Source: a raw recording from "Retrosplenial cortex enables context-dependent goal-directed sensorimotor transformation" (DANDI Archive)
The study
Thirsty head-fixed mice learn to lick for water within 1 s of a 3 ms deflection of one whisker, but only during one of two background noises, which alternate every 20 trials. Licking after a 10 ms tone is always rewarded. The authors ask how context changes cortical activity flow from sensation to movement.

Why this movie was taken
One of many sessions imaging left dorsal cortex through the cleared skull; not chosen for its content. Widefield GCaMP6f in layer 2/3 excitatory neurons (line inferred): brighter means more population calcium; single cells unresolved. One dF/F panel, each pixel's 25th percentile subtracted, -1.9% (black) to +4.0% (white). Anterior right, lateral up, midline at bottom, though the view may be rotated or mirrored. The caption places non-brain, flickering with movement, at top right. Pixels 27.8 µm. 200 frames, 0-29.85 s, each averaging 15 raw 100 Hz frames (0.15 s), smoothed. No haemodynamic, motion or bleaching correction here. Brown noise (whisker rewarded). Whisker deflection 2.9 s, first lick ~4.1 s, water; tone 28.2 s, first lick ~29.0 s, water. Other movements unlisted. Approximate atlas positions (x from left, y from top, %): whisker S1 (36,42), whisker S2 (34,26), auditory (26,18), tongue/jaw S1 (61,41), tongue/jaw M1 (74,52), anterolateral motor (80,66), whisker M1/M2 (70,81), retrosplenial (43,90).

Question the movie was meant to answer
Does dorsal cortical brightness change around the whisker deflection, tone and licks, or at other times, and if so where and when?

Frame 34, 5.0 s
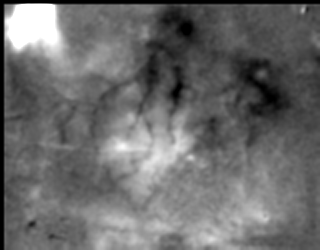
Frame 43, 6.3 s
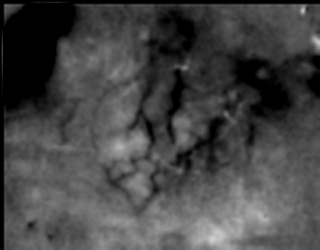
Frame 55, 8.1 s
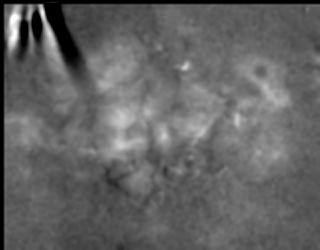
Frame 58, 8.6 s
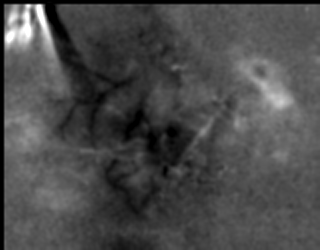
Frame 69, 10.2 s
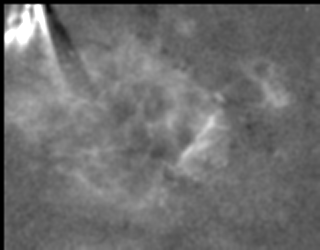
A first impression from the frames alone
The deepest tissue-wide darkening follows weak unprompted activity, not the strongest lick response. Seen: after modest foci at 8.1 s, whisker cortex darkens along vessels by 8.6 s and then across the whole territory, off the bottom of the scale, by 9.3 s. A similar broad darkening at 25.1 s follows the 23.4-24.4 s foci. After the far stronger 3.8-5.7 s responses, darkening stays mostly within discrete vessels and the tissue between stays near or above reference. Known: local activity raises blood volume, and blood absorbs fluorescence. Inference: dark amplitude does not scale with the preceding calcium. Possible causes are calcium masking blood during licking, an arousal-driven or spontaneous vascular event, or a true drop in firing below baseline. A GFP-only mouse shows vessel-centred dark patches, so blood is the default, but the mismatch in size and tissue pattern is not explained.

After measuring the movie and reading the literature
Touch cortex darkens deeply after weak activity
In one awake mouse, a broad patch of touch-related cortex dimmed for about one second after weak unprompted activity, more than after one stronger licking response, but without a blood-sensitive channel we cannot say whether blood or quieter neurons caused it.

First, what is missing: no reflectance channel, behaviour video or spikes are in these files, so the cause cannot be tested, and image displacement was not registered.

The observation holds in this movie. After modest unprompted activity at 8.1 s, whisker S1 and S2 fall to the bottom of the display for about 0.6 s and return by 10 s; true depth is greater because the display clips. Both named dark events (2 of 2) are deeper in whisker S1 than the trough after the lick, but there is only one usable lick. In the event core the lick was more than twice as bright, yet its later trough shallower (+2.07 then -0.68%, against +0.91 then -1.70% or lower). Selecting the darkest pixels biases this; the direction holds across the analysed cortex and in the most lick-activated pixels. It fails in tongue/jaw S1, which is darkest after the lick. Larger S1 peaks do not give deeper troughs (n=16).

Surface vessels add a second fact. Their contrast is greatest at 6.0-6.8 s, and near zero at 9.15-9.3 s, when tissue is darkest, even in never-clipped pixels. Posterolateral branches do darken just before, and the 25.1 s event has clear vessel contrast, so blood is not absent.

The pattern is not general. It is full in 1 of 4 GCaMP mice (RD051, both sessions), partial in RD054, and reversed in RD039 and RD052, where the deepest darkening follows licks. Of 15 deep dark events in 5 GCaMP movies, only 3 have as little vessel contrast, one of them vessel-led and clipped. A GFP mouse also makes a broad patch at or below -1.6%, after movement.

I favour delayed tissue blood, unmasked as calcium decays (about 50%). A true drop in layer 2/3 activity is close behind (about 38%), chiefly because vessel contrast stays absent on recovery, unlike RD054. Movement is less likely.

Averaging 15 frames and light smoothing cannot create a 3% fall in 0.6 s. Percentile subtraction sets where zero lies, clipping hides depth and vessel contrast, and 30 s clips from sessions of over an hour limit the count.

The source paper uses stimulus-aligned averages and its imaging Methods describe no haemodynamic correction. Nearest known is haemodynamic occlusion in GFP mice (PMC12119086). What is left is a single-mouse separation of tissue darkening from surface-vessel dilation. Reflectance with pupil and whisker video would decide it.

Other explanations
1. True drop of layer 2/3 activity, such as a brief local off-state, then rebound (about 38%). For: no vessel contrast at the trough or on recovery; fast fall (-2.97% in 0.6 s); dark map anticorrelates with the whisker-evoked map (r=-0.72); RD051's second session has discrete bright foci inside dark patches. Against: no reference channel; fast recoveries (2.6-2.8% in 0.6 s) also occur in RD052 and RD054 where vessels dilate; of 15 dark events with tissue below -0.8% in the 5 GCaMP movies, only 3 have contrast/tissue of 0.15 or less, and one of these 3 (RD054) is plainly vessel-led and affected by clipping; GFP darkens broadly without calcium.
2. Arousal-driven or spontaneous vascular event unrelated to local activity: part of the blood account, not separable here.
3. Movement or pressure on the brain (about 8%). For: the GFP patch follows displaced vessel edges; a line-like vessel brightens near the dark area in this movie. Against: no embossed edges and low fine-texture energy during the event. Not tested by registration.
4. Baseline or display effect (a few per cent). Subtracting each pixel's 25th percentile moves zero but cannot make a 3% fall in 0.6 s; 'below zero' is not 'silent'.

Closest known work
Nearest opened: PMC12119086: in GFP mice, haemodynamic occlusion gives changes comparable to activity sensors, varying by region and correlated with vessel area. Same: darkening or brightening without calcium. Differs: averages at locomotion and visual stimuli, not single dark events compared with preceding calcium. Left as new: one mouse in which tissue darkening and surface-vessel contrast separate in time and depth does not follow preceding brightness.
PMC7758068 (opened): blood volume and arteriole dilation in NREM and REM two to five times those evoked by stimulation. Differs: reflectance, sleep lasting tens of seconds.
PMC10592480 (opened): neural events followed by HbT increases, 1.5 s lag used. Differs: correlation states, red indicator, corrected data.
PMC12632314 (abstract only): optogenetically induced ON/OFF periods in awake mice. Differs: induced.
PMC7647397 (abstract only): sources of widefield fluorescence.

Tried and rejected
Recovery speed as a test for calcium: rejected, since RD052 and RD054 recover as fast with dilated vessels. Rebound against dark map: first gave -0.88 because the trough frame was the subtracted baseline; independent baselines give -0.32 to -0.43, so not used. High-pass principal component as vessel index: in GFP it captures displaced edges, so GFP vessel contrast was not scored. Vessel contrast in clipped pixels was discarded and repeated in never-clipped pixels. RD054's low vessel contrast at its trough is no longer used as support for blood because of clipping. Searches for hypoxic pockets and awake off-states gave no matching report.

